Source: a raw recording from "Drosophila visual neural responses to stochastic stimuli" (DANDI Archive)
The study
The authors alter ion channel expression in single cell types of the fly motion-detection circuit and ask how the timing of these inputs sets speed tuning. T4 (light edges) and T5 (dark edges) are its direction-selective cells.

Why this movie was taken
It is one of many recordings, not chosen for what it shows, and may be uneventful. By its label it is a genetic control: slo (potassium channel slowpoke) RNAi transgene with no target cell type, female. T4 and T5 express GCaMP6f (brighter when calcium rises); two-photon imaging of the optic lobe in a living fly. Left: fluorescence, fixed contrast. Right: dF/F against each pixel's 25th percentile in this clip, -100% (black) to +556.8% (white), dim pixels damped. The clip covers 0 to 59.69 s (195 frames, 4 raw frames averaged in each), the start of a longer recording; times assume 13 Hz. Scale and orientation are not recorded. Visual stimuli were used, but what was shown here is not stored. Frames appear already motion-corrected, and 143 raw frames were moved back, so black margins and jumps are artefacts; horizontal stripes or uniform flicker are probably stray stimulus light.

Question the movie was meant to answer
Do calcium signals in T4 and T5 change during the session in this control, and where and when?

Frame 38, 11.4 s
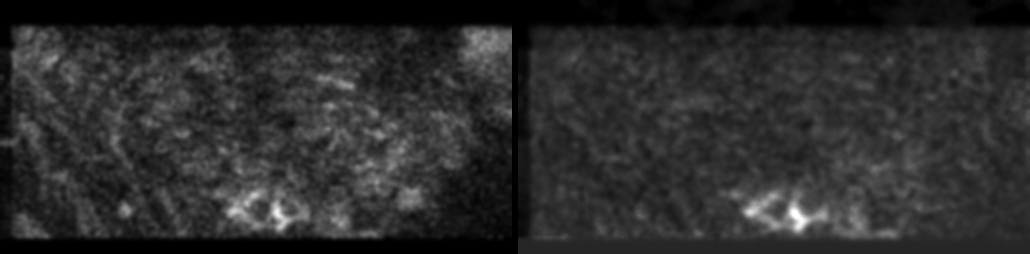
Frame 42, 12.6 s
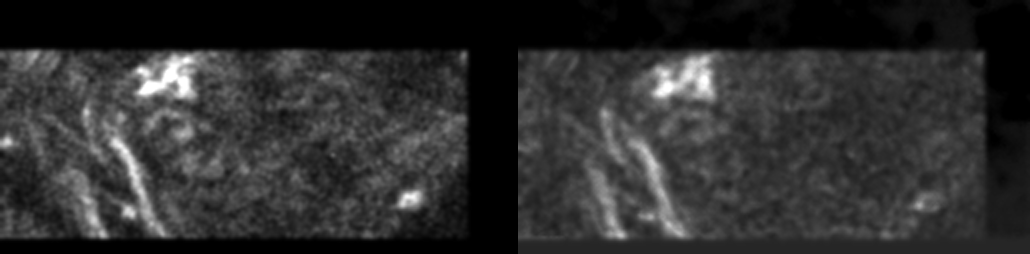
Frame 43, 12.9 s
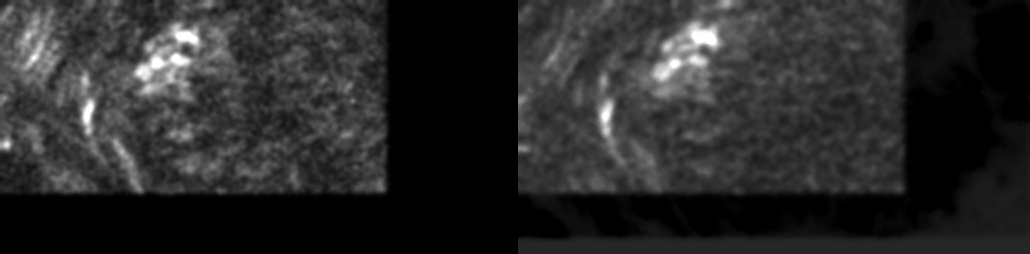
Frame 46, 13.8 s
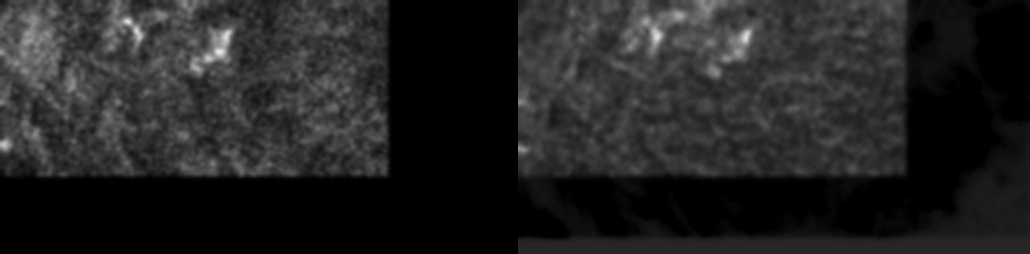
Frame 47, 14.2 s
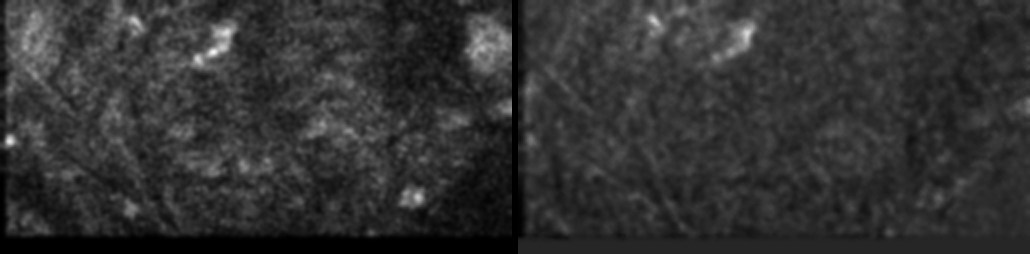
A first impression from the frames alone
The field jumps may be caused by the calcium sweeps: registration may have pulled each active group toward one fixed place. Seen: the black margins show which way each stored frame had been shifted, and the shift changes with where the activity is. Groups in the lower neuropil (11.7, 23.7, 59.7 s) lose the upper field; groups at the opposite margin (12.9, 13.5, 24.9 s) lose the lower field; beads on the lower border far from the fibres (59.4 s) go with a sideways shift of the opposite sign. If the margin offsets are undone by eye, most of these groups land near the same place, close to the middle of the stored field. The cluster at 34.5 s already lies near there and its frame is not shifted. Inference: the deposited motion correction probably treated sparse, bright T4/T5 activity as displaced tissue, so a travelling response could look stationary in the stored file and fixed regions of interest would mix different columns. Against it: 12.6 s and 33.5 s do not fit, 11.4 s fits only partly, and 28.0-31.1 s was displaced without an active group. Stimulus-evoked brain or body movement is the alternative.

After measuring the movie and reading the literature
Motion correction misplaced frames during strong neural activity
In this fly recording the motion correction seems to have shoved frames aside by mistake, mostly when groups of neurons lit up; the shoves usually brought the lit group nearer the middle of the picture, but one such shove in a second fly took it away from the middle, so why it happens is unknown.

The cause of these jumps could not be tested: unregistered frames, the template and the code were not available, and attempts to recreate the jumps mostly failed. What follows separates what is seen from that.

T4 and T5 cells respond as compact bright groups in dim neuropil, awkward material for motion correction because the brightest thing is the signal. The first reader suggested that correction had chased it.

The jumps are real. After moving back, fibres and cell bodies fit the reference within 2 px in 19 of 19 fully displaced frames. In 12 of 12 frames of one shift type the lower sensor edge stays at the same tissue row as in quiet frames, while 19-24 px are lost above. I infer that registration added this shift; moving tissue would have carried the edge with it. The second type cannot be tested this way. The black margins and ghost edges come from moving back and averaging four frames, not from biology.

The jumps favour strong activity: 15 of 27 strongly active frames against 10 of 168 others, though a loose threshold shows no link. In five of six events the shift brings the group nearer the field centre, on average from 42 to 20 px. Permutation gave p = 0.003, but the six events come from four episodes, so that value is optimistic.

The proposed mechanism is weaker. Shifts fall into two recurring vectors, not one per position. Seven of 25 displaced frames have no active group, seven of 27 strong frames do not jump, and frame 151 moves its group away from the centre. In a second fly, one episode has a vector similar to the second type and takes the group off centre. Four other flies have two or no raw frames moved over 8 px, by caption.

Ordinary scores against this clip's own reference reproduced none of 18 jumps, with the caveat that lost field was filled from the median. An unnormalised, range-limited match hit six of six jumps of the second type and none of 12 of the first, and moved most quiet frames. A quarter-frame limit appears in one published method; that is only a lead.

My reading is an artefact: unstable registration, probably triggered at times by sparse activity. PatchWarp already notes that neural brightness can disturb registration, so only this file's description is new. The source paper could not be read, so whether its authors excluded such frames is unknown. Users of this file should check alignment to landmarks before measuring fixed regions; the effect on responses was not measured.

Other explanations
1. Brain or body movement of 30-70 px. For: jumps cluster at response times; residuals of 2-3 px at frames 108-112 suggest small real movement. Against: sensor edge in 12 of 12 mode A frames, jumps within four raw frames, recurring vectors. About 0.1 for mode A, 0.2 for mode B.
2. Active group matched to a bright patch in an unknown template (first reader). For: 5 of 6 events nearer the centre. Against: a patch added to the template predicted at most 4 of 18 jumps, at the highest amplitude, where strong undisplaced frames began to jump too; second fly. About 0.15 as sole cause.
3. Search-limit or template instability, with activity as one trigger. For: recurring vectors, jumps without activity, a similar vector in a second fly. An unnormalised central match limited to 32 x 64 px hit 6 of 6 mode B frames. Against: it hit 0 of 12 mode A frames, and kept only 7 of 26 quiet and 3 of 7 strong undisplaced frames in place, so it is not the pipeline. About 0.5.
4. Ordinary whole-field correlation fooled by activity. Against: 0 of 18 with raw, phase and high-pass scores, 0 of 18 with L2/overlap and windowed, 0 of 18 with normalised central crop, where a frame-113 template moved 15-16 of 18 but to wrong places, 0 of 170 with noise. Lost field was filled from the median, which favours staying put.
5. Made by the movie file. The black margins come from moving frames back, and ghost edges in mixtures come from averaging four frames; neither is biology. That the move-back itself was wrong is opposed by landmarks in 19 of 19 frames.

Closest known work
Nearest: PMC9142688 (PatchWarp; opened, passages read). It states that changing relative brightness of neurons can affect the correlation between template and target, and normalises local intensity for that reason. Same: activity as a cause of registration error. Differs: mouse cortex and patch warps; no abrupt rigid jumps of tens of px. What is left as new is only the description of jumps in this file.
PMC6305597 (opened, passages read): template matching with a maximum shift of a quarter of width and height. Same: a limit near mode B. Differs: no such failure in the passages read; not known to be the pipeline used here.
PMC12121936 (opened, passages read): registers on a red structural channel, which should avoid the problem; mouse axons.
PMC9518861 (opened, passages read): intensity artefacts caused by motion, the reverse direction.
PMC9088923 (opened, passages read): motion correction software; no matching result there.
PMC6884396 (opened, searched for imaging terms): no registration text found.

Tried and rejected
Permissive activity threshold (35 units, area over 40 px): 144 of 195 frames active, no association. The strong threshold was chosen after seeing this; 400, 800 and 1200 px give odds ratios 7.5-19.8.
First centroid measure, threshold 25: 191 frames active, dropped.
Simulated registration, clip's own median or mean: 0 of 18 with all normal scores. Displaced frames as template: 12 of 18 but 0 of 38 controls stayed; masking activity cut the raw score to 5 with frame 39 and 11 with frame 92, so this says only that landmarks match.
Bright patch in template: at most 4 of 18.
Step-edge detection gave false hits in quiet frames; only sharp edges used.
Regression of margin shift on centroid in rec_15982205: slopes -0.07 and +0.18, so no centring, but drift is mixed in.
Not run: unregistered frames; fixed-region responses before and after realignment.

